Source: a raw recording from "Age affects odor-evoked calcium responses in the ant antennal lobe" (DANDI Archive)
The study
The authors image the antennal lobe of living clonal raider ants (Ooceraea biroi) by volumetric two-photon microscopy during odour stimulation, to ask whether odour coding differs between ants about two weeks and about two months old. The stimuli are five general odorants, two alarm pheromones and the paraffin oil solvent.

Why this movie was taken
It is one of many recordings, not chosen for what it shows: a 20-day-old worker given 48% 3-hexanone, a general odorant, triggered from 2.4 to 7.4 s. GCaMP6s reports calcium in Orco-positive olfactory sensory axons in the glomeruli. Right antennal lobe; up is lateral, right is anterior, but the picture may be rotated or mirrored. Top row: mean of 4 planes 25-70 µm deep; bottom: 4 planes 85-130 µm deep. Left: fluorescence, contrast set separately for each row. Right: dF/F against the first 3 volumes (dark grey none, brighter a rise, black a 25% or greater fall). Forty volumes, 1.21 s apart, 0 to 47.18 s; 0.385 µm per pixel. Only 8 of 33 planes are used, so other glomeruli are missed. Planes are aligned in x and y only: depth shifts can cause flicker or bright and dark mottling, and bleaching slow dimming; neither is corrected.

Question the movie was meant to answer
Does calcium in the glomeruli change around the odour stimulus, and if so where, when and in which direction?

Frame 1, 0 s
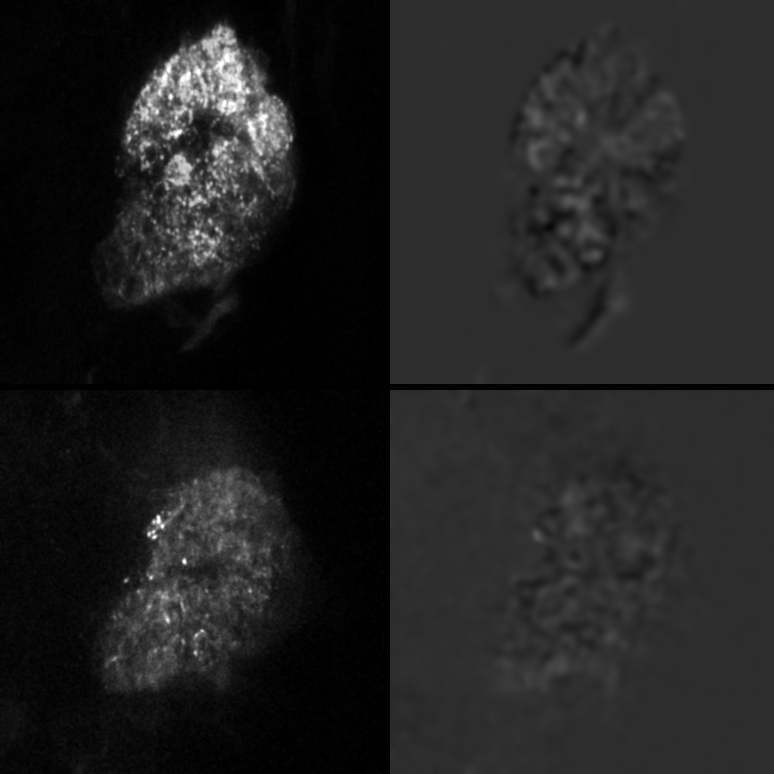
The antennal lobe is at rest, 2.4 s before the odour trigger. Its neuropil is filled with the axon endings of Orco-positive olfactory sensory neurons, whose cell bodies lie in the antenna. In insects generally, neurons expressing the same receptor converge on one glomerulus, where they excite projection neurons and local interneurons; clonal raider ants have about 500 glomeruli. When an odorant opens receptor-Orco channels, spikes reach these endings and calcium enters, so GCaMP6s brightens. It reports sensory input, not projection-neuron output, and rises and decays over seconds. The experiment asks which glomeruli 3-hexanone recruits.

Resting fluorescence already outlines the lobe. The shallow planes show densely packed, granular axon terminals, a compact bright glomerulus near the centre, and beside it a dim core, probably with few sensory endings. Baseline brightness mixes GCaMP expression with resting calcium, so the bright glomerulus need not be active. Deeper neuropil looks more uniform, with bright puncta along one edge that I cannot identify. The dF/F maps show only fine, paired light and dark mottling, as slight tissue movement would give, and no glomerulus-shaped rise. This volume also belongs to the baseline, so values near zero are expected.

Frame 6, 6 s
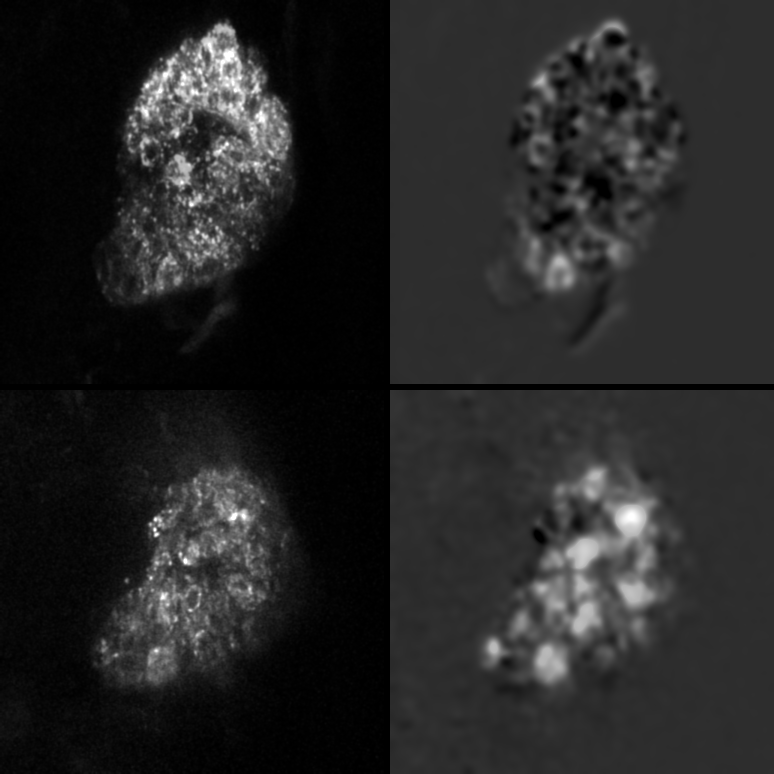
Orco-positive axon terminals deep in the lobe are now receiving odour-driven input, because calcium rises in compact, glomerulus-sized patches during the odour window. The 3.6 s volume showed none. At 4.8 s the strongest patches lit up, one anterolateral (nearly double its resting fluorescence) and one at the medial edge (if the stated orientation holds), with weaker starts in a small posteromedial glomerulus and near the centre. By 6 s all had strengthened and others joined, so that nearly half of the deep neuropil was raised. The lag of 1.2-2.4 s after the trigger fits odour delivery, receptor activation and GCaMP6s rise, sampled only every 1.21 s.

The number of responding glomeruli is uncertain. The edge puncta have dimmed and the dark core in the shallow planes has widened, so the brain has probably shifted slightly in depth. Such a shift can mottle the map but would not readily double or triple fluorescence in whole glomeruli. The shallow map is mostly mixed mottling, except for a ring-like rise directly above the medial patch, which also began at 4.8 s and is perhaps the same glomerulus. The resting-bright glomerulus shows no rise.

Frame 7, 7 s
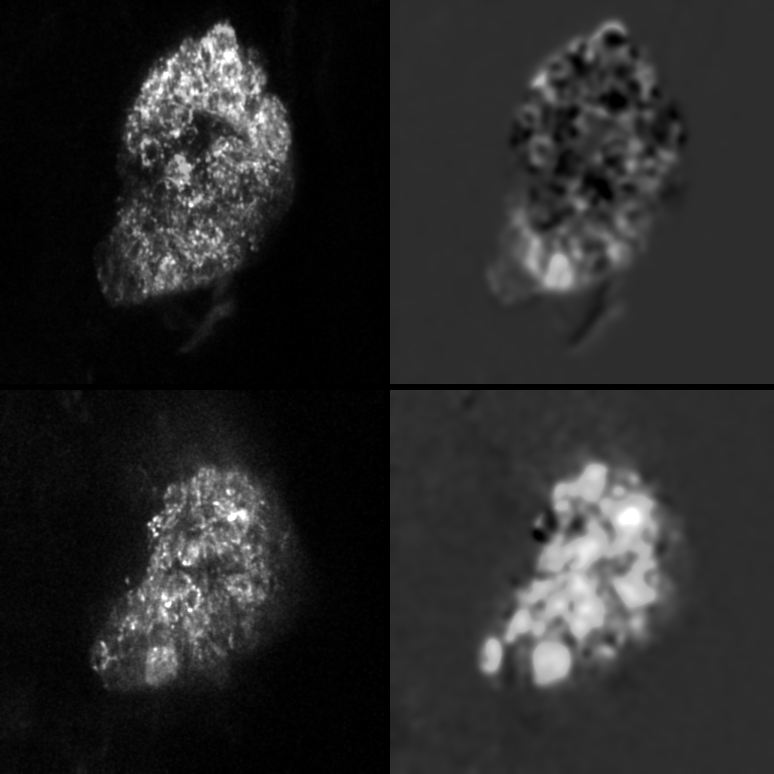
Calcium keeps building in the deep sensory terminals as the odour pulse nears its end, and more glomeruli join: about three quarters of the deep neuropil is now raised. The medial glomerulus has filled to a solid round body, standing out more clearly in raw fluorescence than at 6 s, and a small oval one at the posteromedial edge has joined it. Their sharp outlines suggest that whole terminal arbors are being driven together, as expected if each glomerulus collects one receptor type. The anterolateral patch is still the strongest in the dF/F map, while patches between these have spread and merged.

The shallow anatomy has barely changed since 6 s, so a new depth shift is unlikely and most of this added rise is probably calcium; that weakens my earlier concern about displacement. The shallow ring above the medial glomerulus has also filled in, supporting one glomerulus spanning both depths, and shallow neuropil on either side of it is rising too. The lateral shallow lobe is not.

The broad recruitment may reflect the high odour dose engaging less sensitive receptors; in honeybees, more glomeruli join as concentration rises [PMC3474990]. Plane averaging and scattered light could also blur neighbours together. Continued spiking and slow GCaMP6s accumulation could both sustain the climb.

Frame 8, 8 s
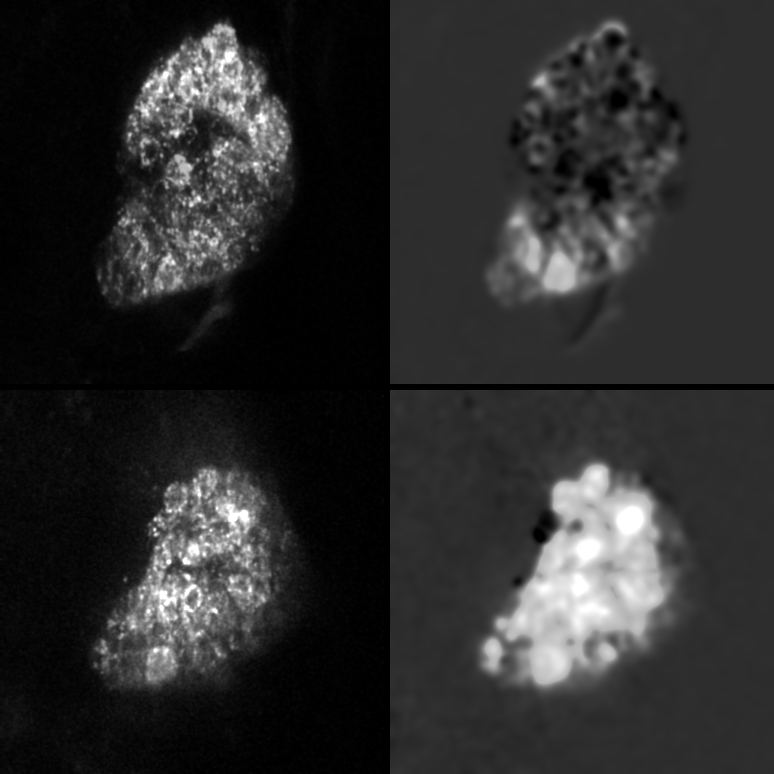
Calcium is still climbing in the deep sensory terminals about 1 s after the trigger ended, so the response outlasts the command. Odour lingering in the air line or at the antenna could keep receptors firing, and slow GCaMP6s kinetics would add lag; this frame cannot separate them.

Glomeruli now differ in timing. The medial one has slowed to a small further gain and the small posteromedial one has not grown, while the anterolateral patch rises to more than four times its resting fluorescence and the central spots climb steeply. Gaps between patches have filled until most of the deep neuropil is raised. Different receptor sensitivities or presynaptic inhibition could produce such differences, but neither is tested here.

This near-continuous recruitment is probably mostly real input. Another 3-hexanone recording from this ant shows an even broader deep rise, whereas a recording with an alarm pheromone shows no broad rise at all. Blurred light may still merge neighbours, so glomeruli cannot be counted. The shallow planes also argue against a uniform rise: the medial part of the lobe strengthens on both sides of the medial glomerulus, while the lateral neuropil keeps its old mottling.

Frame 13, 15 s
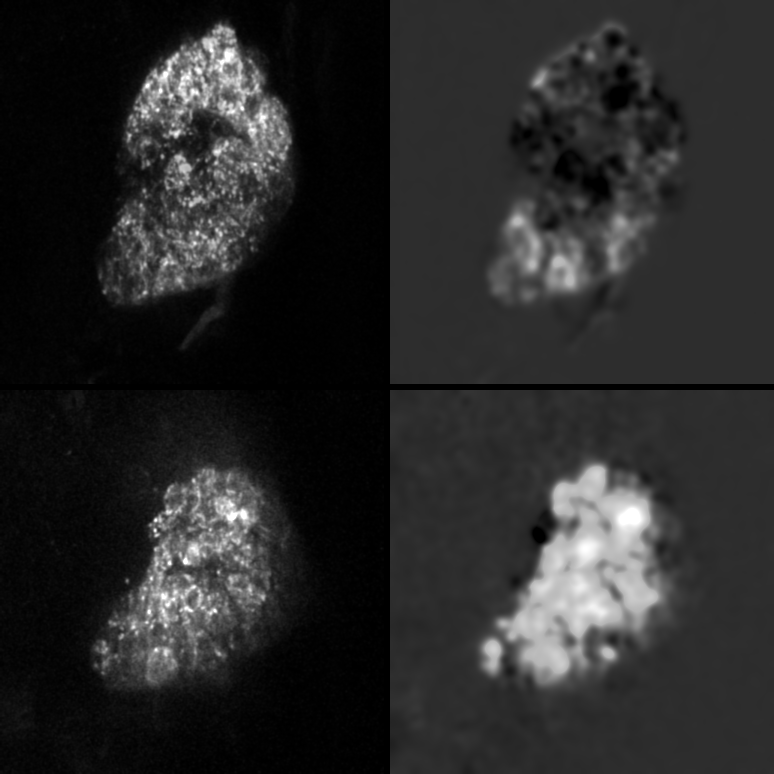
The sensory terminals have passed their peak and calcium is slowly clearing. The deep response was broadest and strongest near 10 s, when mean deep fluorescence was more than double its resting level, then eased, and by 15 s dark gaps have reopened between glomeruli. The decline is slower than the rise and uneven: the anterolateral glomerulus remains brightest in the dF/F map, while the medial one stays solid until about 13 s and then becomes patchy.

About two thirds of the peak deep signal survives 7 s after the trigger ended. GCaMP6s decay alone would probably not hold it so high, since calcium leaves this indicator family at about 1-5 per second at 20 °C [PMC5138832], so lingering odour or continued firing may contribute. The shallow medial lobe declines in parallel. It also peaked near 10 s and is still well above baseline on both sides of the medial glomerulus, whose shallow part has thinned from a filled body toward a ring. This parallel course at two depths favours residual calcium over displaced tissue.

Negative areas in the lateral shallow lobe have broadened slightly, but movement or bleaching could cause that, so I would not call it inhibition.

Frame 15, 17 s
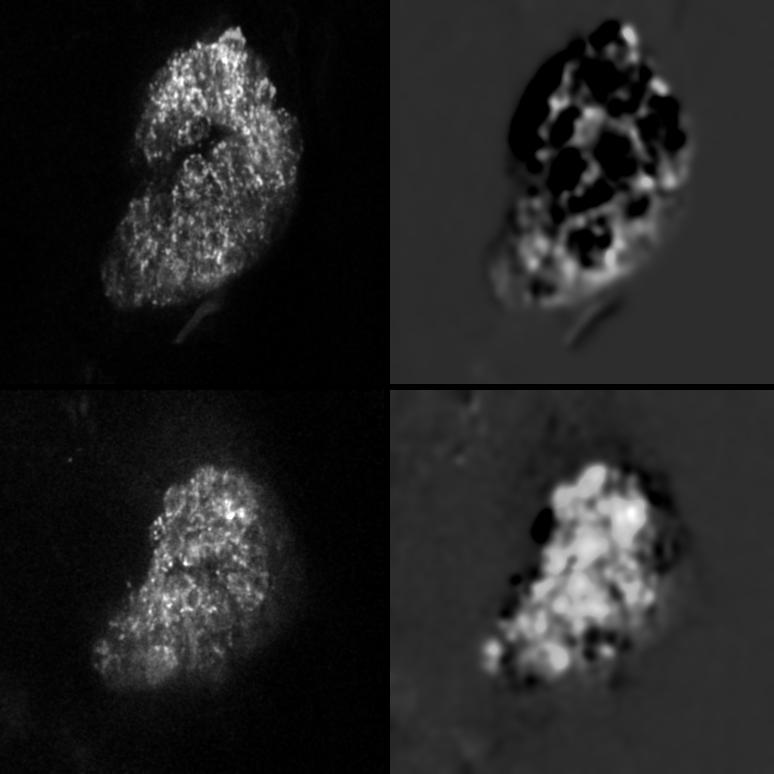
The superficial brain has lurched, probably because the ant moved, while calcium was still clearing from the deep sensory terminals. Between 16 and 17 s the shallow lobe changes outline, its dark core narrows to a slanting cleft, the resting-bright glomerulus disappears, and terminals smear into parallel streaks. This is too abrupt and too coordinated for calcium dynamics. The large negative patches and bright network there therefore compare different tissue with the baseline, and say nothing reliable about inhibition or excitation.

The deep anatomy hardly changes in the same volume, so the movement was probably brief and caught mainly the shallow planes as they were scanned. The deep map therefore remains readable. From 15 to 16 s, before the jump, the anterolateral and central glomeruli fade, gaps widen between them, and the ring above the medial glomerulus weakens while the shallow anatomy stays in place. The dark margins around the deep lobe were also largely present by 16 s. By 17 s the anterolateral glomerulus is still the brightest, though smaller. The medial glomerulus's new compact bright spot could be slight motion rather than renewed firing, as its mean signal does not rise.

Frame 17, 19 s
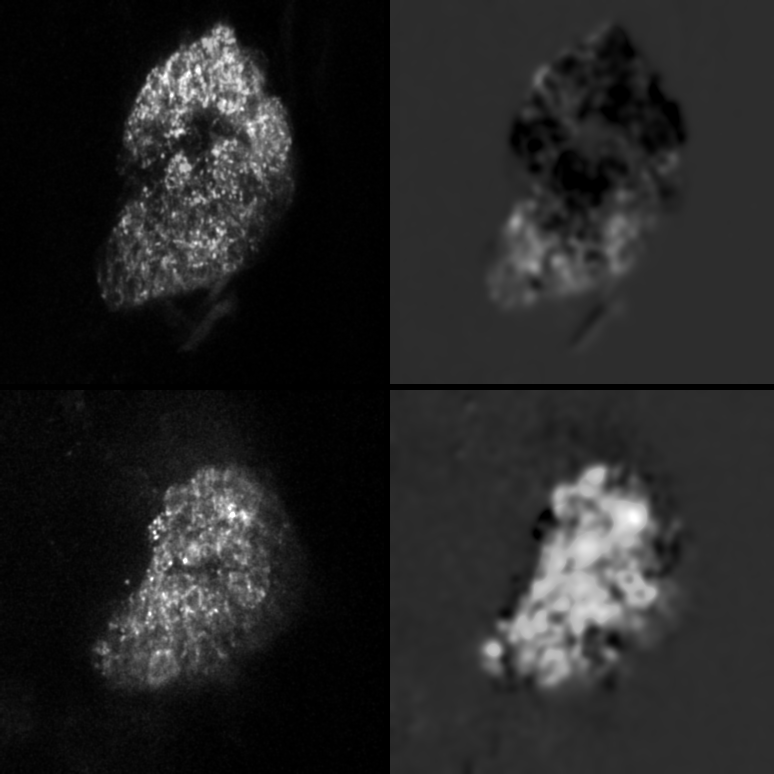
The brain is settling after the lurch, and the deep sensory terminals still hold raised calcium about 12 s after the trigger ended. By 18 s the shallow lobe has largely regained its earlier anatomy: the broad dark core and the resting-bright glomerulus return, while the streaks and the bright network vanish. Such rapid reversal supports movement as the cause of the 17 s pattern.

Shallow dF/F is now split, mostly negative laterally and positive medially. The medial gain was there before the lurch, from the odour period onward, and has simply continued to shrink through it, so residual calcium in medial terminals is its likeliest explanation. The lateral loss also began before the lurch. It is about as large as in a recording from this ant without a broad response, so slow bleaching, with some displacement, would account for it without inhibition.

In the deep lobe, several glomeruli regain a little signal at 18 s, most clearly the small posteromedial one, so part of their 17 s dip was motion. The surviving anterolateral, central and posteromedial signal is credible as slow calcium clearance, perhaps with lingering input. The medial glomerulus holds its bright spot at 18 s, then becomes patchy and ring-like, through fading calcium or a small depth change.

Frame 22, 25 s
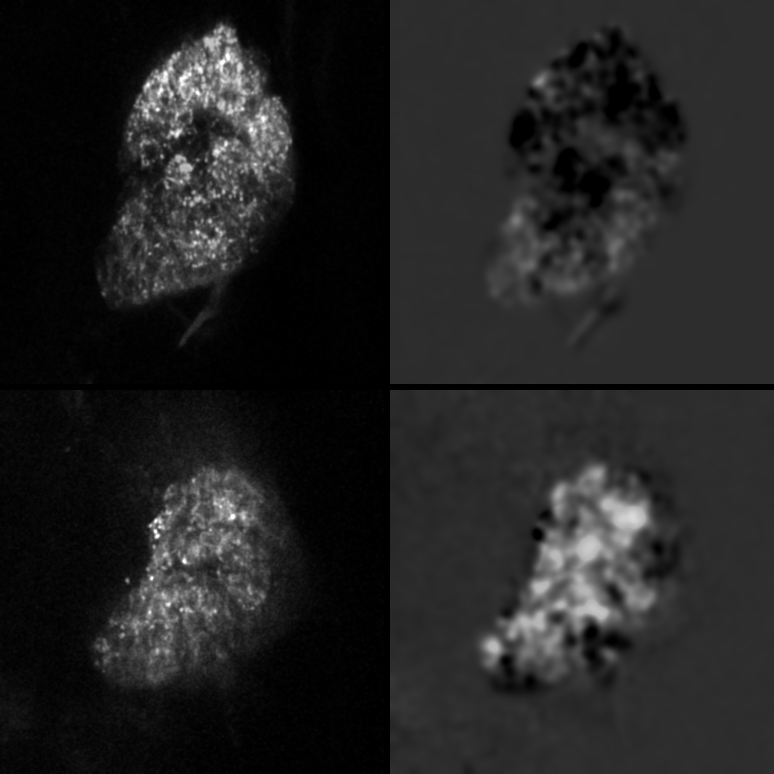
Calcium keeps clearing from the deep sensory terminals, unevenly from one glomerulus to the next. Between 19 and 25 s the nearly continuous signal breaks into separate glomerulus-sized patches. The anterolateral, central and small posteromedial glomeruli still have about twice their resting fluorescence or more, while the medial one loses its outline in raw fluorescence and nears baseline. Bleaching may add to the decline, but alone would be expected to dim neighbours more evenly. Terminals may differ in calcium load, extrusion or lingering receptor input.

Almost 18 s after the trigger ended, GCaMP6s kinetics alone are unlikely to explain the remaining signal. In flies, too, some sensory axons keep raised calcium after odour offset [PMC5960692], and another 3-hexanone recording from this ant stays raised at least this long. The shallow medial gain keeps shrinking in step with the deep decline, as fading calcium would, while the lateral losses hardly change.

A shallow ring above the medial glomerulus reappears at 21-22 s, then blurs. With small shape changes in nearby structures, this looks more like depth flicker than renewed firing. The spreading negative patches at the deep medial margin are likewise not secure evidence of inhibition.

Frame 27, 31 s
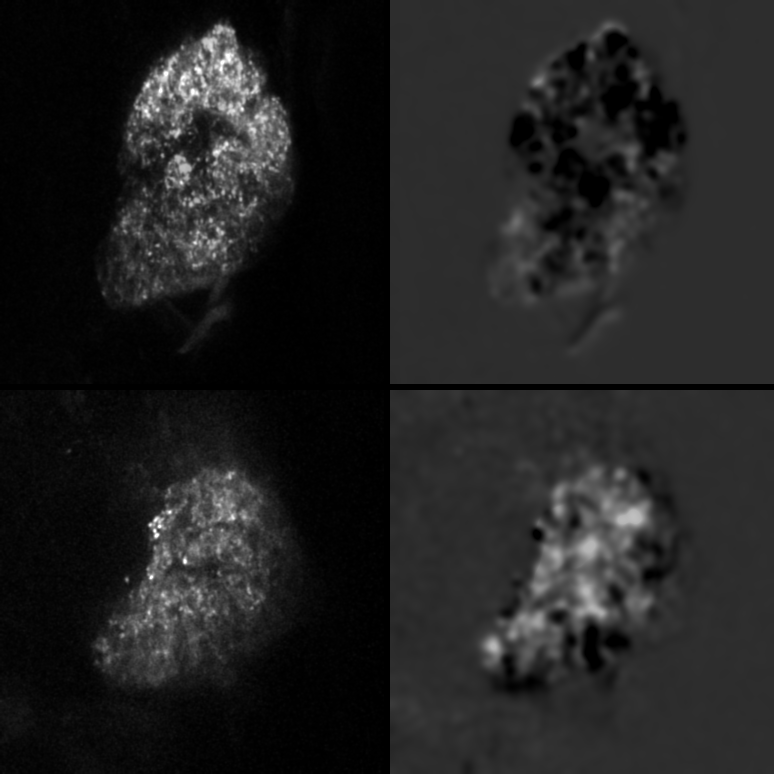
The deep sensory terminals keep losing signal, and across the deep lobe the loss is gradual. The anterolateral glomerulus fades in almost every volume from 25 to 31 s. One central glomerulus holds until 28 s and then drops by 29 s, while another has already lost much of its signal by 28 s and then stays level, so there is no step common to all. By 31 s the anterolateral and central glomeruli have shrunk to small cores and stand out only faintly in raw fluorescence, while the small posteromedial glomerulus still has about twice its resting fluorescence.

A smooth overall decline with different courses in different glomeruli fits calcium clearance and fading receptor input, with bleaching beneath it. The shallow lobe shifts briefly at 28 s, when the rise above the medial glomerulus disappears and only partly returns, so a small depth change probably distorts individual glomeruli. The shallow medial gains otherwise keep shrinking to about baseline, as in the deep lobe, while lateral losses persist.

The same deep glomeruli remain highest about 24 s after the trigger ended. This favours a residual odour response there, although a small offset from movement could add to it.

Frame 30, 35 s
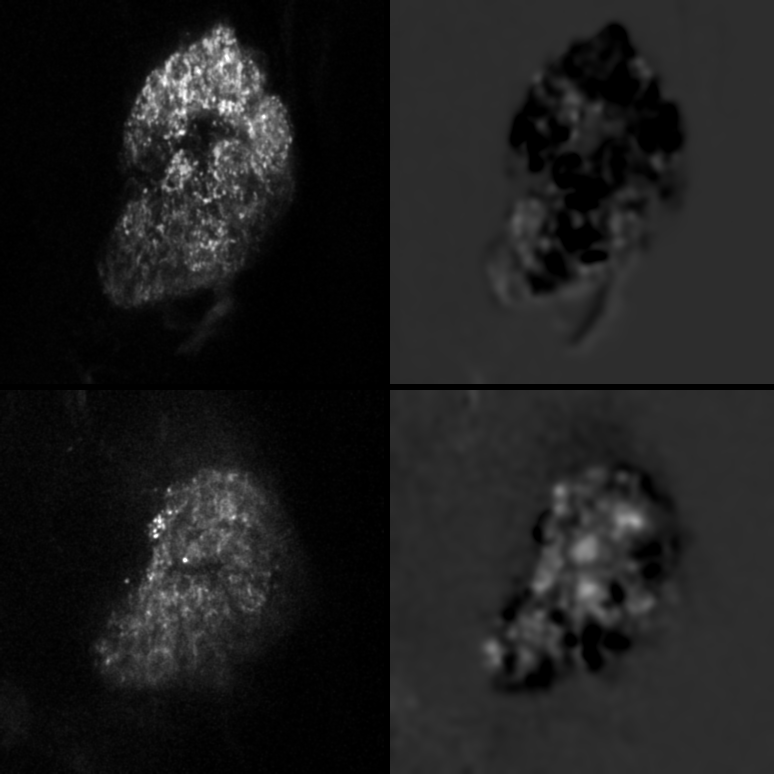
Calcium in the deep sensory terminals has fallen further, and another small brain movement at 35 s adds to the apparent loss. From 31 to 34 s, before the movement, the anterolateral and central glomeruli each lose roughly a third or more of their remaining rise, while the small posteromedial glomerulus fades less. Most of the deep neuropil is now near or below its baseline. The anterolateral glomerulus fragments at 34 s, then shows a compact core again at 35 s without any gain in mean signal; that is more likely depth flicker than renewed firing, since the odour trigger ended about 28 s ago.

At 35 s the shallow lobe changes in a single volume: the resting-bright glomerulus loses its compact outline, the dark core becomes more distinct, and losses merge across much of the neuropil. The deep lobe dims at the same time, as does the haze just outside its lateral edge. Neither inhibition nor calcium clearance would readily coordinate all this, so displacement is the better explanation, on top of slow bleaching.

The anterolateral and central glomeruli still stand above their neighbours. Their persistence across this shift weakly favours residual calcium, but an offset left by movement remains possible.

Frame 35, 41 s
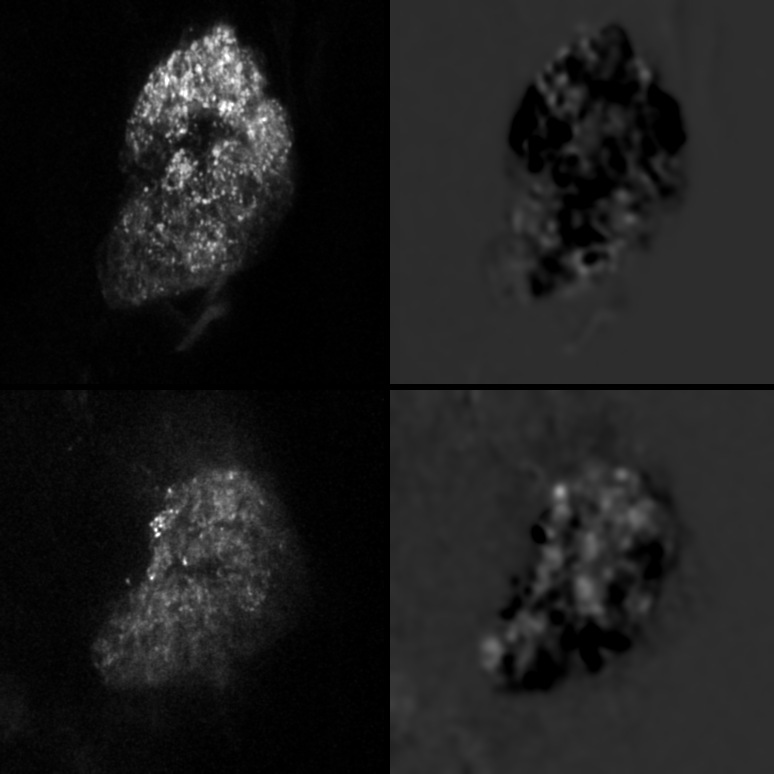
The deep sensory terminals have lost most of what remained of their odour-period signal, about 34 s after the trigger ended. At 36 s the brain largely reverses its 35 s shift, with the resting-bright shallow glomerulus regaining its compact outline and the small posteromedial glomerulus recovering the signal it lost. The anterolateral core breaks into mottling, but its mean signal hardly changes in that volume and then declines gently until 39 s, while the central patches stay nearly level. Its compact shape thus depended partly on depth, whereas the slow fading is what clearing calcium and bleaching would produce.

At 40 s the whole deep lobe dims, its margins darken, and about half of this reverses by 41 s. Calcium is unlikely to fall and recover across so many glomeruli within two volumes, so brief displacement fits better than inhibition. By 41 s the anterolateral glomerulus barely exceeds its neighbours. Weak gains remain in the central glomeruli and a clearer one in the small posteromedial glomerulus, where residual calcium is most plausible. A spot near the edge puncta has stayed almost constant while the others faded, so displaced tissue is a likely cause there.

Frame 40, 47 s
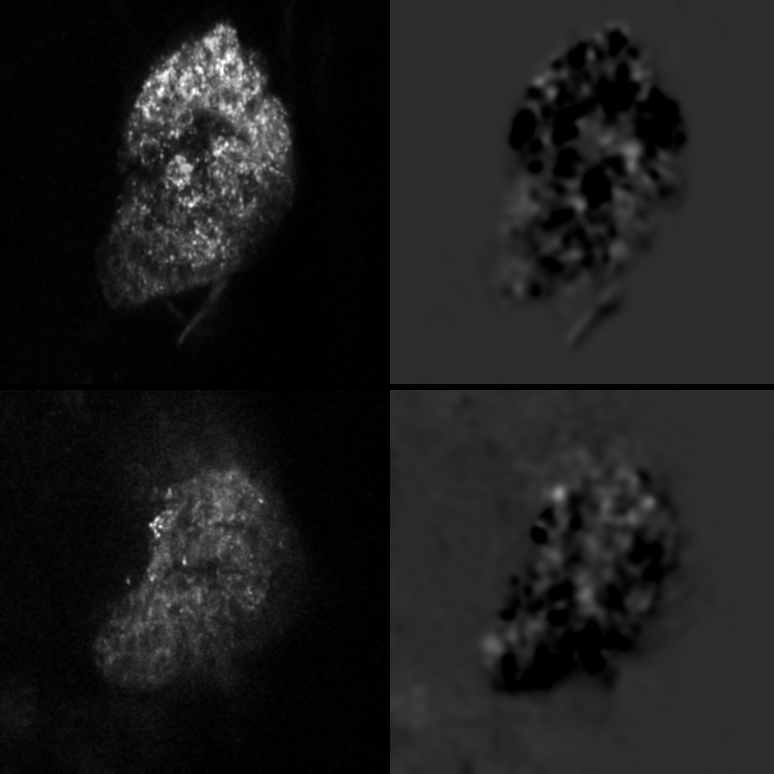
The deep sensory terminals end the recording with little secure odour-evoked calcium, about 40 s after the trigger ended. The central glomeruli hold weak gains until 44 s, then drop by 45 s and remain low. The small posteromedial glomerulus fades too but stays the most raised, about a third above baseline, while losses merge along the medial margin. Bleaching and displacement could explain those losses without inhibition: deep planes lose roughly a fifth to a third over the same time in recordings without a broad odour response. Bleaching also lowers the apparent zero, so modest residual calcium could be hidden.

The brain is still moving. The shallow pattern is rearranged at 45 s, changes little at 46 s and is rearranged again at 47 s, when the thin process beside the lobe sharpens and the ring above the medial glomerulus is gone. The patterns at 45 and 47 s resemble earlier volumes, as expected if the brain drifts among a few positions.

Overall, the best-supported response is a calcium rise in many deep glomeruli and in the medial shallow lobe from about 5 s, peaking near 10 s and then declining over tens of seconds. How many glomeruli responded, and when each returned to rest, remains uncertain.

